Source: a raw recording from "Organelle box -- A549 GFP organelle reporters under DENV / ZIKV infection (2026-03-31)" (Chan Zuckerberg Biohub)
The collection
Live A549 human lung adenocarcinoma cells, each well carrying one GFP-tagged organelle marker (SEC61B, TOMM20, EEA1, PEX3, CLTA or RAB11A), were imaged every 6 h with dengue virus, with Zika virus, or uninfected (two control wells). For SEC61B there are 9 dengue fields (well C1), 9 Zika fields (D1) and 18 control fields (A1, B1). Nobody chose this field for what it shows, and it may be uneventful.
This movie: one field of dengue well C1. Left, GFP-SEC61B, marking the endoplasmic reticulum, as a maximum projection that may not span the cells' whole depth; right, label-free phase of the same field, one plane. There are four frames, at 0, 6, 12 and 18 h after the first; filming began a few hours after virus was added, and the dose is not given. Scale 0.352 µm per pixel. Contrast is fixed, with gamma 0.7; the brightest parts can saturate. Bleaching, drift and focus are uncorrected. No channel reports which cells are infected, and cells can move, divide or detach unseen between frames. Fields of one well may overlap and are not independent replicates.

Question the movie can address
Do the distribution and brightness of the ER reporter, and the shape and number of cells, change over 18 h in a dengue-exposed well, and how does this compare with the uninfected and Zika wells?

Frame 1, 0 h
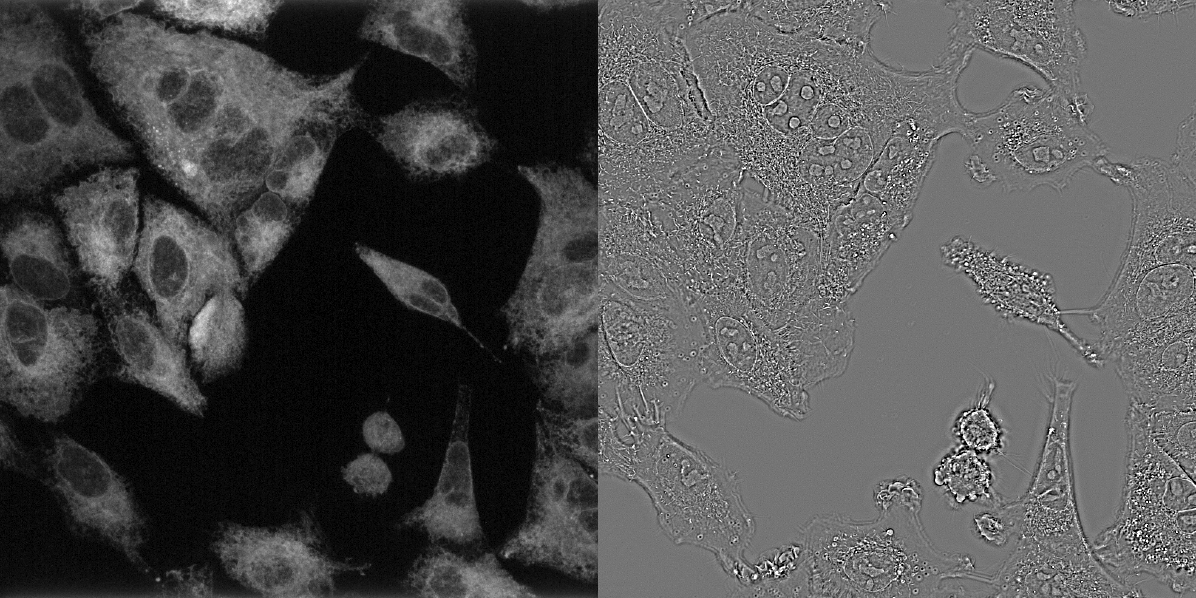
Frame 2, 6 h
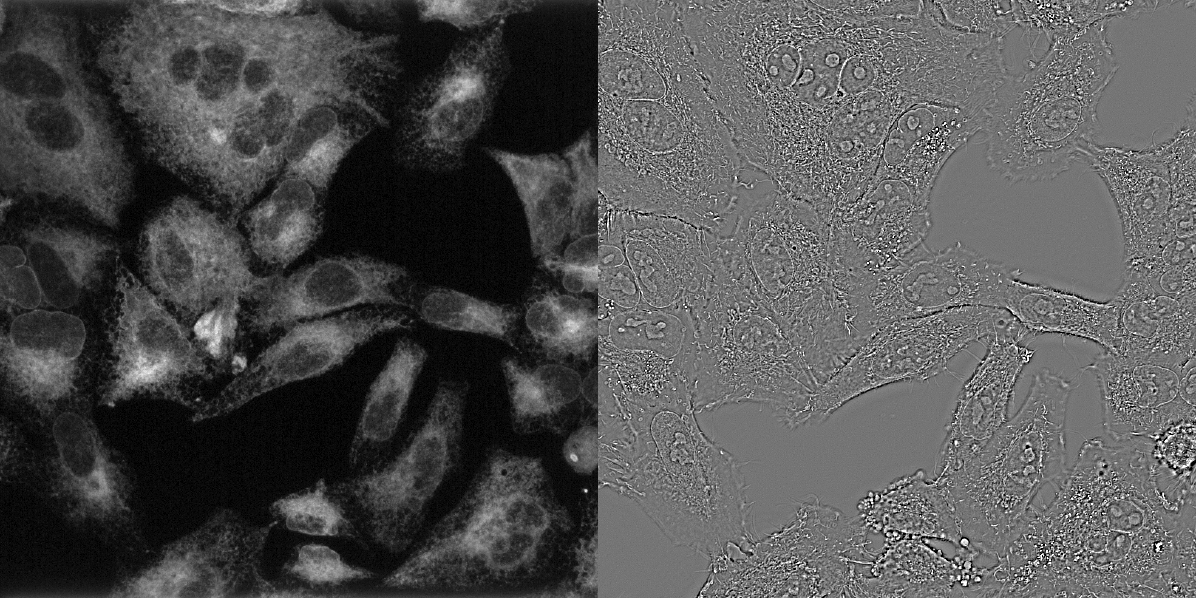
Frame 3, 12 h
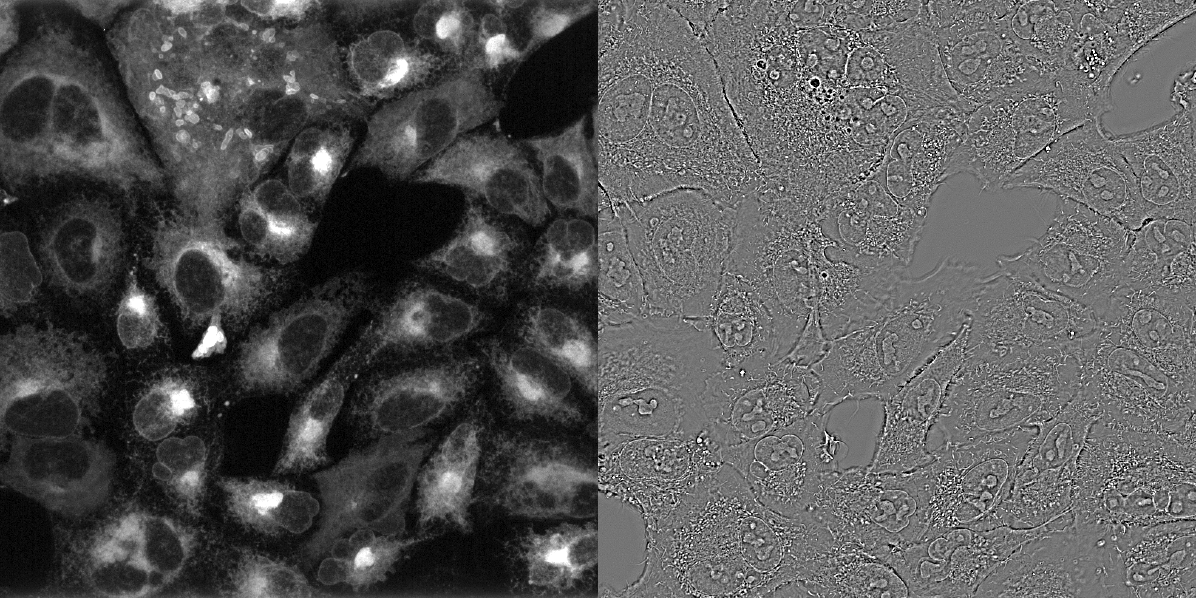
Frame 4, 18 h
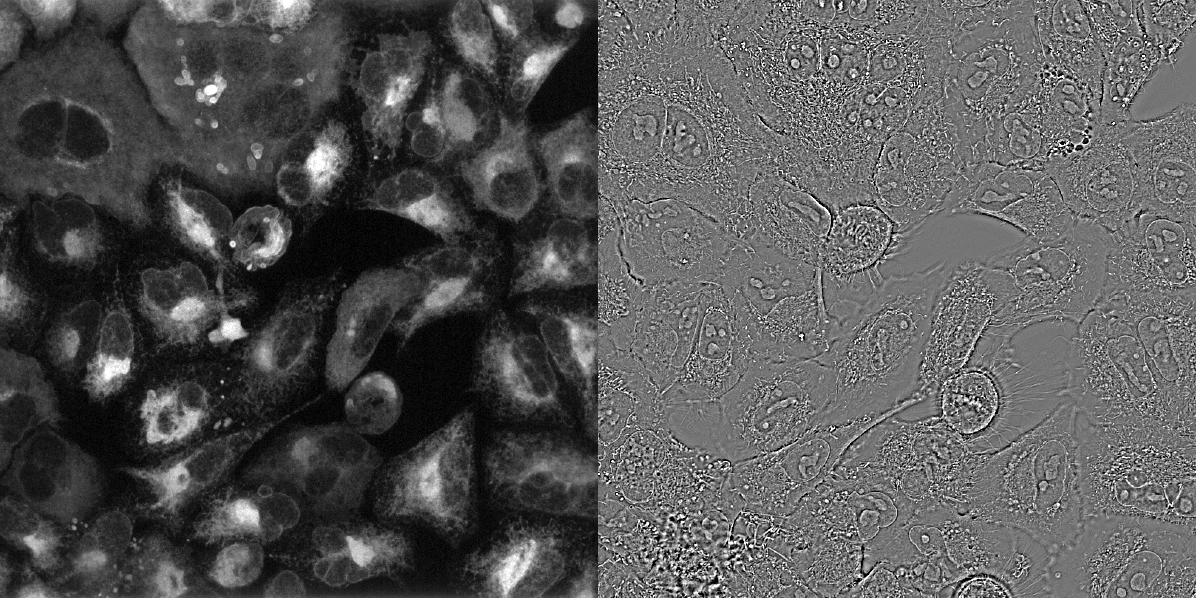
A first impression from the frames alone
Smooth SEC61B haze replaces the lacy network in attached cells, sometimes with a residual perinuclear spot or patch. Hazy cells lose resolvable tubules and much of the sharp nuclear rim yet stay spread. The broad cell carries a small bright spot at 12 h, and a cell in about the same place carries a softer patch at 18 h, so haze and a perinuclear focus can coexist. The nuclei remain darker than the cytoplasm. Free GFP is small enough to enter nuclei, so this exclusion argues against complete release of free GFP and favours finely fragmented ER or membrane-bound or large reporter pieces. A projection through thick cytoplasm could also blur the network.

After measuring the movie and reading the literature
ER mesh turns to haze in some cells
In this dengue-exposed field, two large cells that could be followed changed from a visible mesh of endoplasmic reticulum to a smooth haze by 12 to 18 hours while still attached, and similar hazy cells were seen by eye in other dengue and Zika fields; the cause is untested.

What is missing comes first. No channel shows infection, and there is no second ER marker, unprojected stack, mobility test or blot. Cause and mechanism are therefore untested. A field-wide smoothness score did not separate exposed from uninfected fields.

The ER marker SEC61B normally draws a mesh that thins toward the cell edge. In the later frames of this dengue-exposed field several attached cells instead show an even, filled-in glow, often with a small bright focus. Both cells named by the first reader look like this; whether the broad cells at 12 and 18 h are one cell cannot be established.

The best evidence is two large neighbours that can be recognised in all four frames; 2 of 2 end hazy, though they were chosen for that. The multinucleate cell has a mesh at 0 and 6 h, haze with bright rings at 12 h, and smoother haze at 18 h. The binucleate cell is smooth by 18 h and keeps an arc around its nuclei. Noise-scaled texture ends at 0.028 in both, from 0.060 and 0.039 at 6 h; one uninfected giant cell stays at 0.058-0.071. The numbers are weaker than the pictures: the multinucleate cell measured no rougher at 0 h than at 12 h, and the binucleate cell's autocorrelation did not fall.

Across eye-picked cells, 10 of 11 hazy entries, 10 of 33 uninfected cells and 0 of 9 lacy neighbours have noise-scaled texture at or below 0.0527. Raw texture does not differ from uninfected (p=0.30). By eye, hazy cells appear in 3 of 3 other exposed movies, and whole hazy cells with a focus in 0 of 2 uninfected ones.

Could projection make it? In part: a maximum projection of thick or dense ER, reduced in size, can hide tubules, and uninfected cells have smooth patches. It explains less well a followed cell changing beside sharp neighbours.

Nuclei are darker, but their ratio to cytoplasm, 0.44, matches uninfected cells, 0.46. This argues against free GFP, as the reader said, but does not favour ER fragments over reporter in large cytosolic complexes or a dense tubular matrix. Rim loss was not supported.

I favour late ER reorganisation into condensed ER plus finely divided membrane (45%), over projection blur (25%) and reporter off the membrane (20%).

The record reports nothing of the kind. The nearest paper opened, PMC7708840, shows a dense Sec61beta-GFP crescent with Zika; PMC8026990 shows similar rings under ER stress. What may be new is the mesh-to-haze change in attached cells; those papers were read only in passages.

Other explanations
1. Projection or blur of an intact network in thick, dense or low-expressing cells: about 25%. For: uninfected spots give equally low raw texture (U1 b 0.073, U1 d 0.072); 10 of 33 uninfected cells fall in the hazy range. Against: visible conversion in 2 followed cells beside sharp ones; main-movie GFP sharpness index is steady (0.449, 0.433, 0.430, 0.444).
2. Reporter off the membrane but kept out of nuclei (uninserted GFP-SEC61B with chaperones, or a bound fragment): about 20%. For: filling up to a sharp edge, real ER left as rings or an arc. Against: no direct evidence; TRC40 knockout has a minor effect on endogenous tail-anchored proteins (abstract only).
3. Early death or general stress unrelated to virus: about 7%. For: rounded cells in the same frames. Against: hazy cells spread in phase.
4. Fully free GFP: about 3%. Against: N/C 0.44, as in normal cells.
Whole-frame defocus and saturation: rejected as sole cause; sharp and hazy cells share frames and saturated pixels are at most 0.4%. Bleaching would not by itself convert only some cells.

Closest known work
Nearest opened: PMC7708840 (passages). Same: Sec61beta-GFP and a flavivirus (ZIKV, U87 cells); a dense perinuclear crescent of tubular matrix by STED. Differs: fixed at 48 h, central ER; passages read describe no cytoplasm-filling haze. Left as new: the mesh-to-haze change in attached cells.
PMC10754076 (opened, passages): live ER clustering and perinuclear convergence by flavivirus proteins. Differs: no haze in the passages returned.
PMC9640912 (opened, passages): live DENV reporter; perinuclear ER signal rises over 20 h; protease-released NLS reporter enters nuclei. Differs: no haze in passages returned.
PMC8026990 (opened, passages): ER stress makes ring-like GFP-Sec61beta whorls up to 5 um, resembling the rings in the giant cell. Differs: drug, no flavivirus, no haze in passages returned.
PMC13288479 (opened, passages): ZIKV/WNV in A549, asymmetric aggresome-like ER masses. Differs: no haze in passages returned.
PMC13392929 (opened, passages): review of NS2B3 host substrates; no SEC61 passage returned.
Abstract only: PMC2668765, ER fission into vesicles in stimulated neurons; PMC5702047, redundant tail-anchored insertion routes.

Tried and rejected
Field-wide smooth-tile score: rises in the main movie (0.7, 0.4, 1.8, 6.3%), but is dominated elsewhere by flat dim cells present from 0 h, nuclei and thick cells; uninfected fields reach 4.2%. It went against a virus readout.
Hand spots: several misplaced (e.g. rows 9, 11, 12, 20); only well-placed ones used.
Automatic rim index: no difference; outlines imperfect, and one 'lacy' entry fell in a gap.
Raw texture: no difference from uninfected.
Two more decoded folders were present in the sandbox; I did not read their images, keeping to the five movies opened.

